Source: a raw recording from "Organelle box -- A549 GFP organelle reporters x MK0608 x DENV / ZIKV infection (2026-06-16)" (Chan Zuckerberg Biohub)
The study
Live A549 human lung adenocarcinoma cells, each well carrying one GFP organelle marker and one mCherry virus reporter, are filmed with or without dengue or Zika virus, and with MK-0608 (an inhibitor of viral genome replication) or its solvent DMSO.

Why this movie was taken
It is one field of well C3, dengue virus plus DMSO; companion movies show uninfected and MK-0608 wells. Nobody chose it for what it shows. Top left: GFP-G3BP1, a stress granule marker (maximum projection, which may miss part of the cells' depth). Top right: label-free phase, one plane. Bottom left: mCherry pAL40, a dengue infection sensor; from general knowledge, not the record, such sensors are anchored in the endoplasmic reticulum and move into the nucleus once the viral protease cuts them. Bottom right: merge, GFP green, mCherry magenta. Spinning-disk confocal, 0.353 µm per pixel, 4 frames at 0, 6, 12 and 18 h after the first; filming began a few hours after virus was added, dose not given. Cells can move, divide or detach unseen between frames. Contrast is fixed, gamma 0.7; bright parts can saturate. Bleaching, drift and focus are uncorrected.

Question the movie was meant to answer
Do the distributions of G3BP1 and the dengue sensor change over 18 h in virus-exposed, vehicle-treated cells, and in which cells?

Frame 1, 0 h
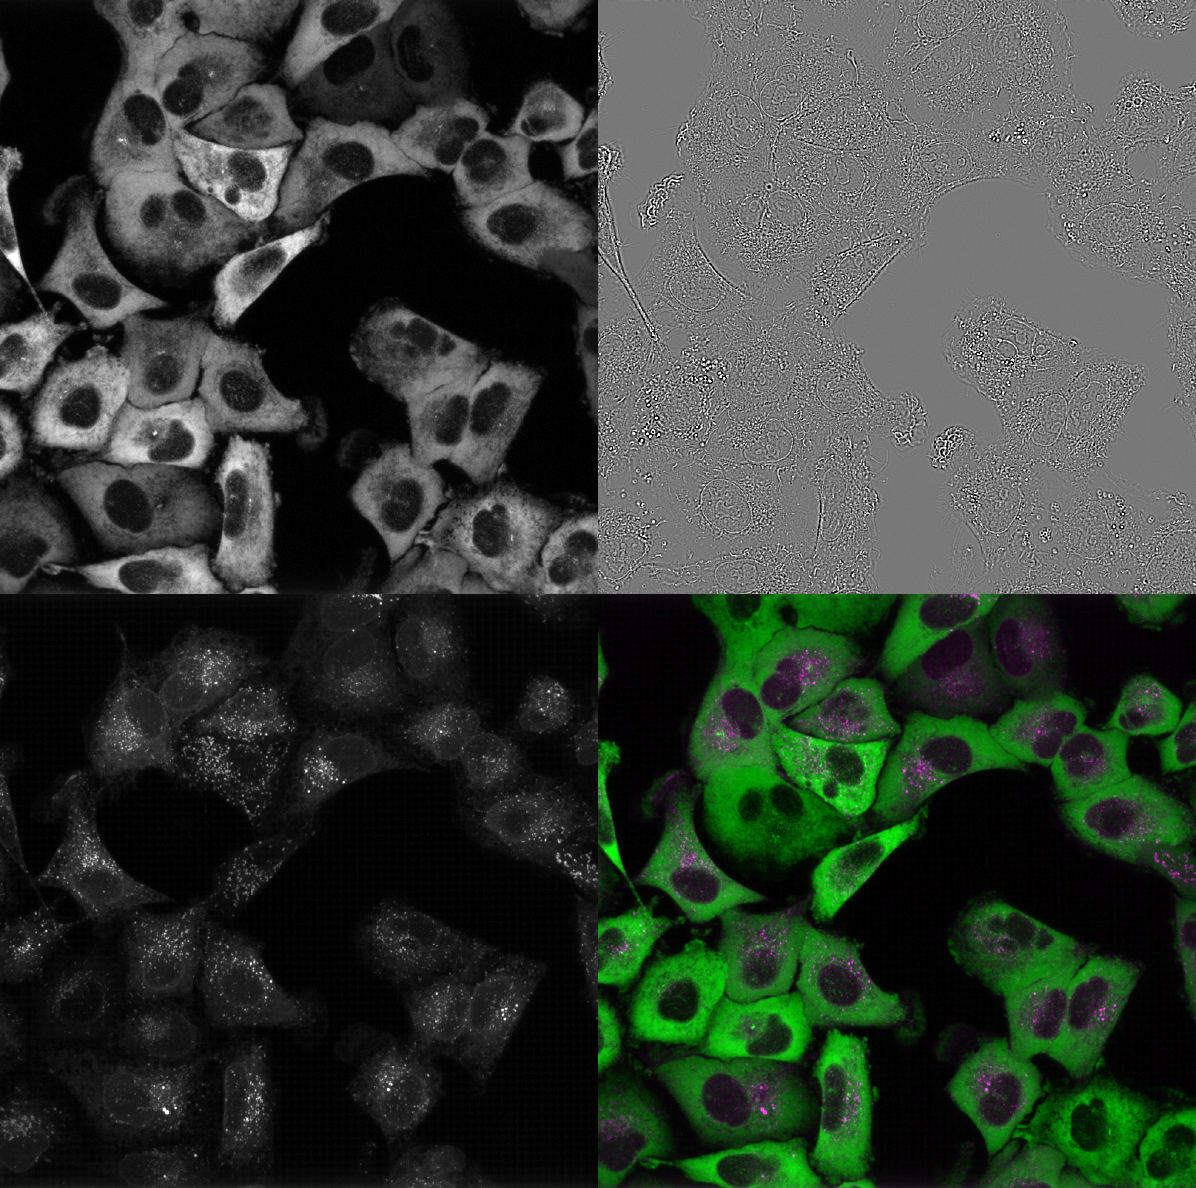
These A549 lung epithelial cells hold G3BP1 dispersed in the cytosol, the usual unstressed state, and no cell shows clear evidence that the dengue sensor has been cut. G3BP1 is an RNA-binding protein. When translation initiation stalls and untranslated mRNA builds up, it condenses with that RNA into stress granules. Here it fills the cytoplasm smoothly and is largely kept out of the nuclei; the few small bright foci, such as one beside a lobed nucleus, are too sparse to call a granule response.

Dengue translates its genome on ER membranes and replicates it there, and its NS2B-NS3 protease should release the sensor's mCherry into the nucleus. In other work, dengue often restrains stress granule assembly, so infection need not produce granules. The sensor now faintly outlines some nuclei, as expected for ER continuous with the nuclear envelope, and no nucleus clearly outshines its cytoplasm. Its bright perinuclear puncta are probably mCherry in lysosomes or aggregates, not demonstrated replication sites. Expression varies, and the large binucleate cell has almost no sensor, so it could be infected without reporting it.

Virus may already have entered, but too little protease would leave the sensor intact. The test is which cells later gain nuclear mCherry, and whether their G3BP1 condenses.

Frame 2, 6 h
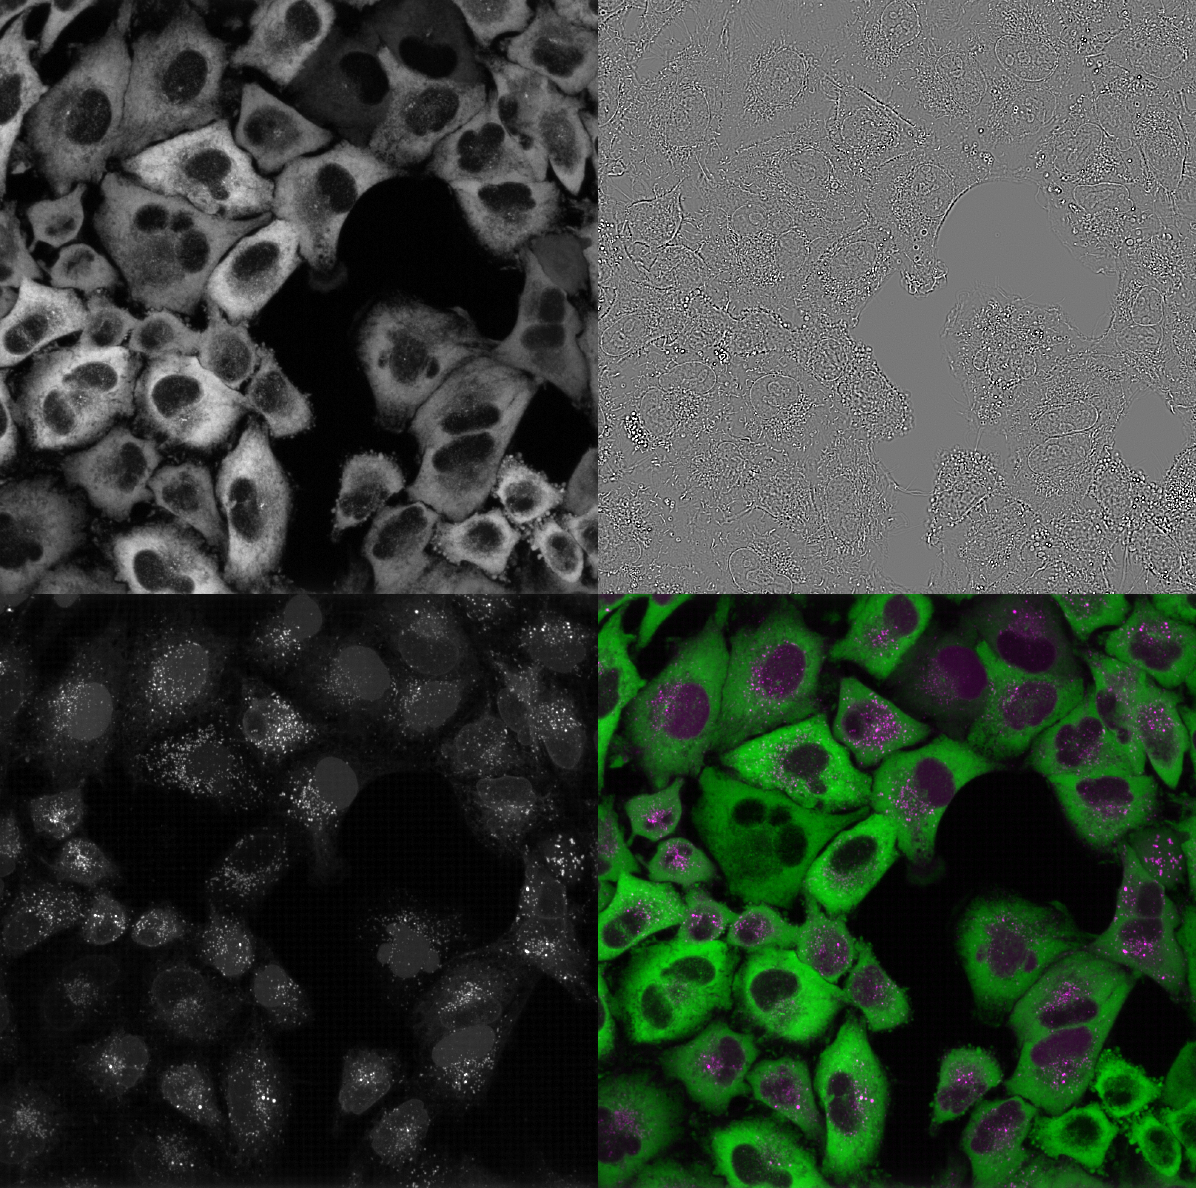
The viral protease has probably become active in a subset of cells, cutting the sensor so that its freed mCherry is imported into the nucleus. Roughly ten nuclei now hold a smooth mCherry fill, modestly brighter than the surrounding cytoplasm, where at 0 h there were only faint outlines. They include the lobed nucleus at the gap's edge, the cell bordering the gap above it, and a G3BP1-poor cell. Two uninfected companion fields show no such smooth fill at this time, and two MK-0608 fields show it only faintly in a few cells, so ordinary sensor turnover does not explain it.

The response is uneven: of two closely apposed nuclei below the lobed one, only the lower filled. They are probably in separate sister cells, though no border between them is resolved. Differences in virus dose, entry time or sensor level could explain this. Perinuclear puncta persist in responders and are as prominent in uninfected cells, so that pool is probably not the main substrate. The sensor-poor multinucleate cell remains unreadable.

G3BP1 stays diffuse in responders and neighbours alike, so cleavage occurs without visible stress granules. That fits viral restraint of granules, but also too little stress to trigger them.

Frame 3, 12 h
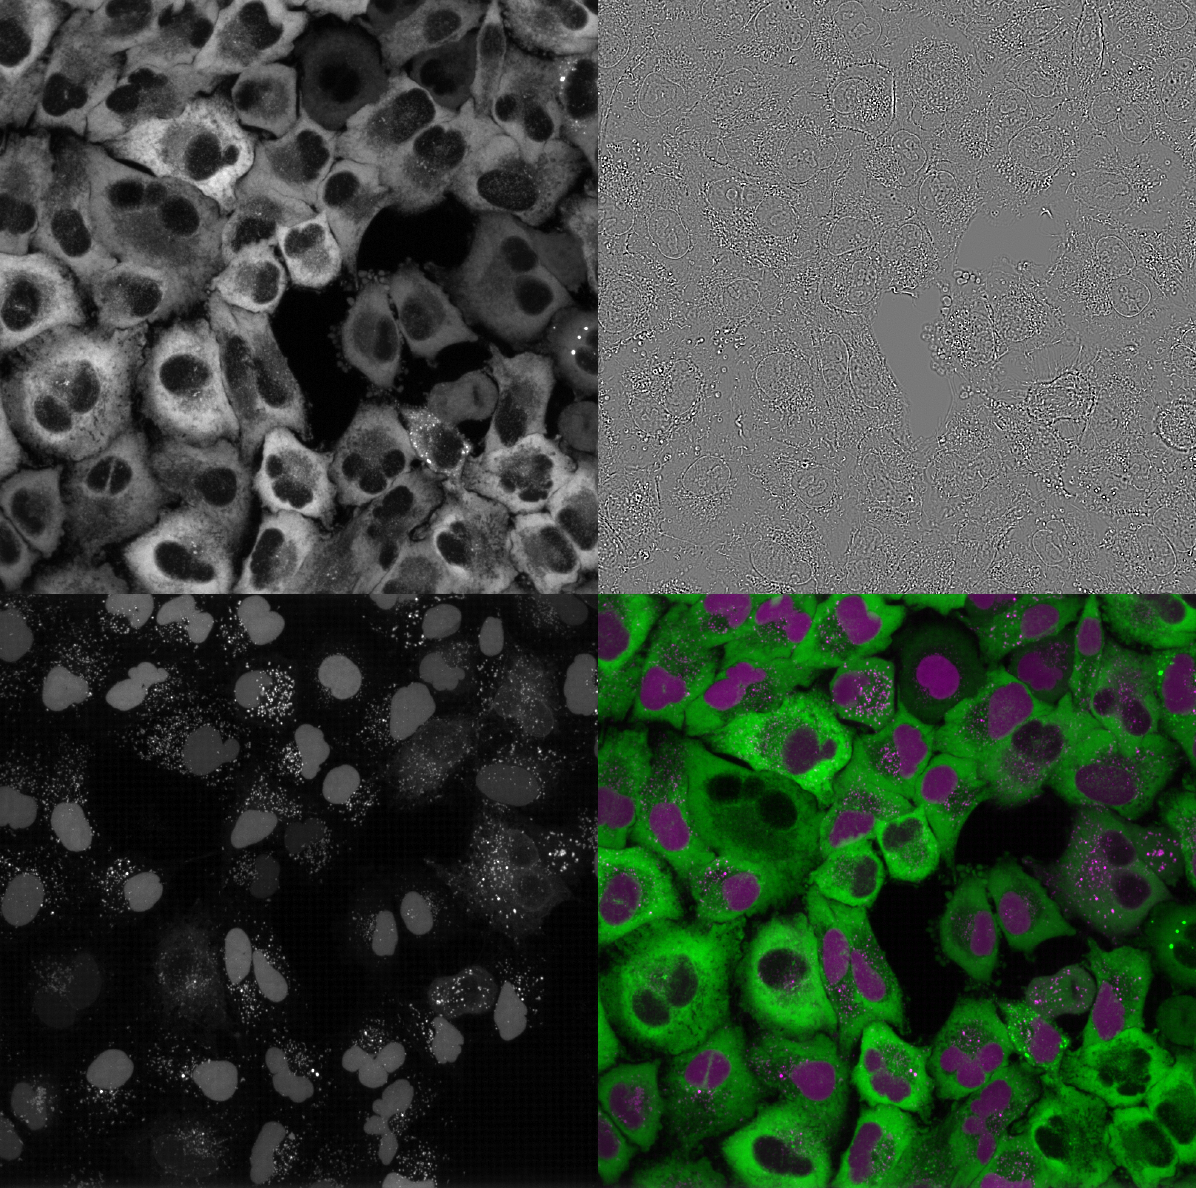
Viral protease activity has probably spread to most cells with readable sensor. More than two dozen nuclei now hold mCherry, many about twice as bright as the brightest at 6 h, while the cytoplasm of these cells has lost most of its diffuse sensor. A shift of one pool into another compartment fits cleavage better than rising expression does. Uninfected companion cells keep their cytoplasmic sensor, and MK-0608 fields have only a few strong nuclei, so the response probably depends partly on genome replication. In A549 cells infectious progeny can appear by 12 h after infection [PMC10653888] and a similar sensor starts moving about 8 h after infection [PMC9640912], so these are probably mostly slower first-round infections.

Some cells hold out: the large binucleate cell beside the gap and a G3BP1-rich cell across it keep sensor in the cytoplasm around dark nuclei, arguing against indiscriminate leakage. A rounded cell at the gap excludes G3BP1 from a plate-like bar and is probably in metaphase, so division continues.

G3BP1 stays diffuse in nearly all responders, but one small cell below the gap and another at the field's edge, both with mCherry-filled nuclei, have bright cytoplasmic foci. These are probably stress granules, so restraint, if it operates, is incomplete. A rounded cell without readable sensor also has a few foci, so granules do not simply track cleavage.

Cells have meanwhile narrowed the gap, so the layer remains motile.

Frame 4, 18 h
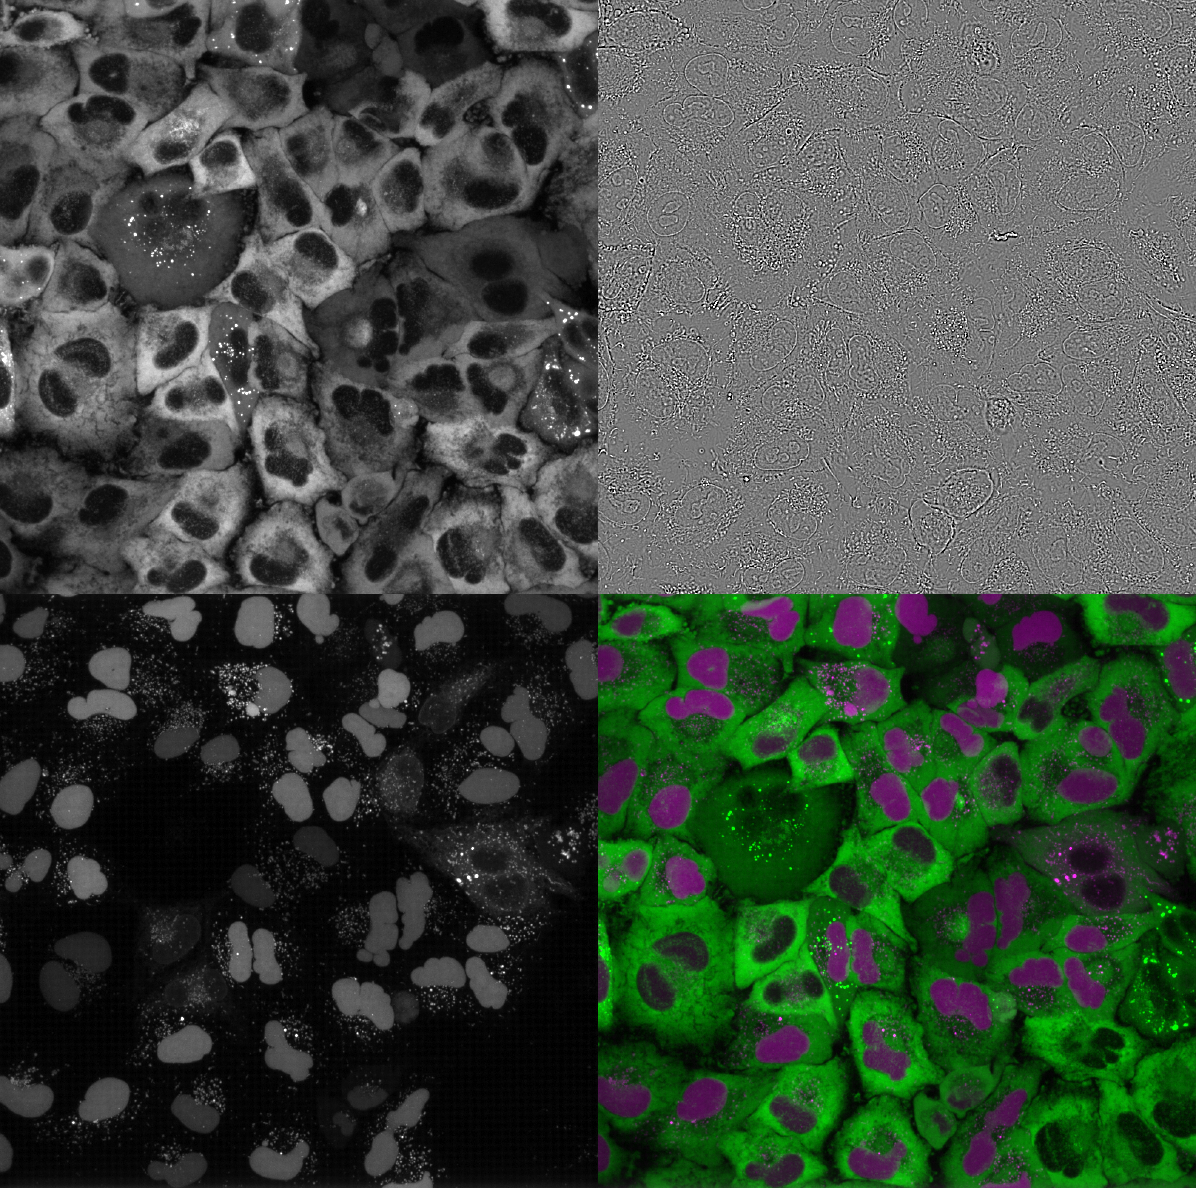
Viral protease activity probably persists in most readable cells, and a minority now also condense G3BP1 into probable stress granules. At least half a dozen cells carry bright cytoplasmic foci; uninfected companion fields show only a small juxtanuclear dot or two per cell. In a similar-looking pair of responders from 12 h, both nuclei keep cleaved mCherry but only one cell has granules, and its cytosol has dimmed, as if soluble G3BP1 were recruited. Translation stress therefore seems to differ between infected neighbours. PKR is a candidate: in dengue-infected A549 cells it drives eIF2α phosphorylation that begins after 12 h and peaks at 24 h [PMC10653888]. The large multinucleate cell and two cells at the field's edge also have foci, but lack the sensor to report infection. The granular cell below the gap is no longer identifiable.

Many responders have deeply lobed nuclei or nuclei indented around a rounded juxtanuclear G3BP1 zone. Two apposed nuclei beside the closed gap are probably those of a 12 h pair whose nuclei were then nearly oval. The rounded zones recur in another dengue field and are not evident in two uninfected fields, although simple lobing occurs there too. Zika concentrates ER into perinuclear replication compartments [PMC10754076], so ER remodelling could press on the nucleus, but the ER is unlabelled here.

The binucleate holdout still excludes sensor from its nuclei, as do two G3BP1-rich cells, possibly daughters of the other. Cells have closed the gap, so infection has not yet destroyed the layer.

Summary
Dengue translates its polyprotein on ER membranes, and its protease should cut the ER-anchored sensor, freeing mCherry to enter the nucleus. At 0 h nuclei were at most faintly outlined. By 6 h roughly ten had filled modestly with mCherry, and by 12 h more than two dozen, many about twice as bright, while the cytoplasm lost most of its diffuse sensor. Most readable cells remained positive at 18 h. This staggered shift fits protease activity starting at different times in different cells, probably mostly in first-round infections.

G3BP1, which condenses with untranslated mRNA when translation initiation stalls, stayed almost entirely diffuse through 6 h. Conspicuous foci, probably stress granules, appeared in three cells at 12 h and at least half a dozen at 18 h. Granules therefore lagged behind sensor cleavage and affected few cells. That fits viral restraint of granules [PMC5225315], weak stress, or the late PKR response reported in dengue-infected A549 cells [PMC10653888]. Cells closed the gap by 18 h, so the layer stayed motile and largely intact.

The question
Largely answered for the sensor, partly for G3BP1. mCherry is absent from nuclei or very faint at 0 h, fills a subset at 6 h, and fills most readable nuclei at 12 and 18 h. A binucleate cell beside the gap and a few G3BP1-rich cells keep their nuclei dark. Two uninfected fields never show strong nuclear filling, so the change goes with virus exposure. Two MK-0608 fields show little at 12 h but many filled nuclei at 18 h, so the drug delayed cleavage without abolishing it. Residual replication or translation of incoming genomes could explain that.

G3BP1 changes in only a minority, at 12 and mainly 18 h. Granular cells include sensor-positive ones and several, among them a multinucleate cell, with too little sensor to read. Comparable granules were not seen in the two uninfected fields and were rare with MK-0608, but so few cells from one well per condition cannot prove that dengue causes them. Six-hour intervals prevent tracking many cells and would miss brief granules; viral staining is needed for cells with little sensor.

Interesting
1. Adjoining responders, with similar nuclear mCherry from 12 h, differ at 18 h: only one has G3BP1 foci. Their stress signalling may differ, perhaps through PKR, or granules may come and go out of phase. The difference is clear, the cause unknown. Filming every few minutes, then staining for phospho-eIF2α and double-stranded RNA, would test this.

2. The binucleate cell keeps sensor around dark nuclei at 12 and 18 h while its neighbours respond. It may have escaped infection, be restricting replication, or express an uncleaved sensor. The persistence is fairly certain, the reason open. Staining for NS3 and viral RNA would separate these.

3. At 18 h several responders have nuclei indented around a rounded juxtanuclear G3BP1 zone. Such zones recur in a second field of this well and are not evident in two uninfected fields, whereas simple lobing occurs in all. Viral remodelling of the ER could press on the nucleus; confidence is moderate that the zones go with infection, low for the cause. The SEC61B wells, electron microscopy and blinded scoring of zones would test it.

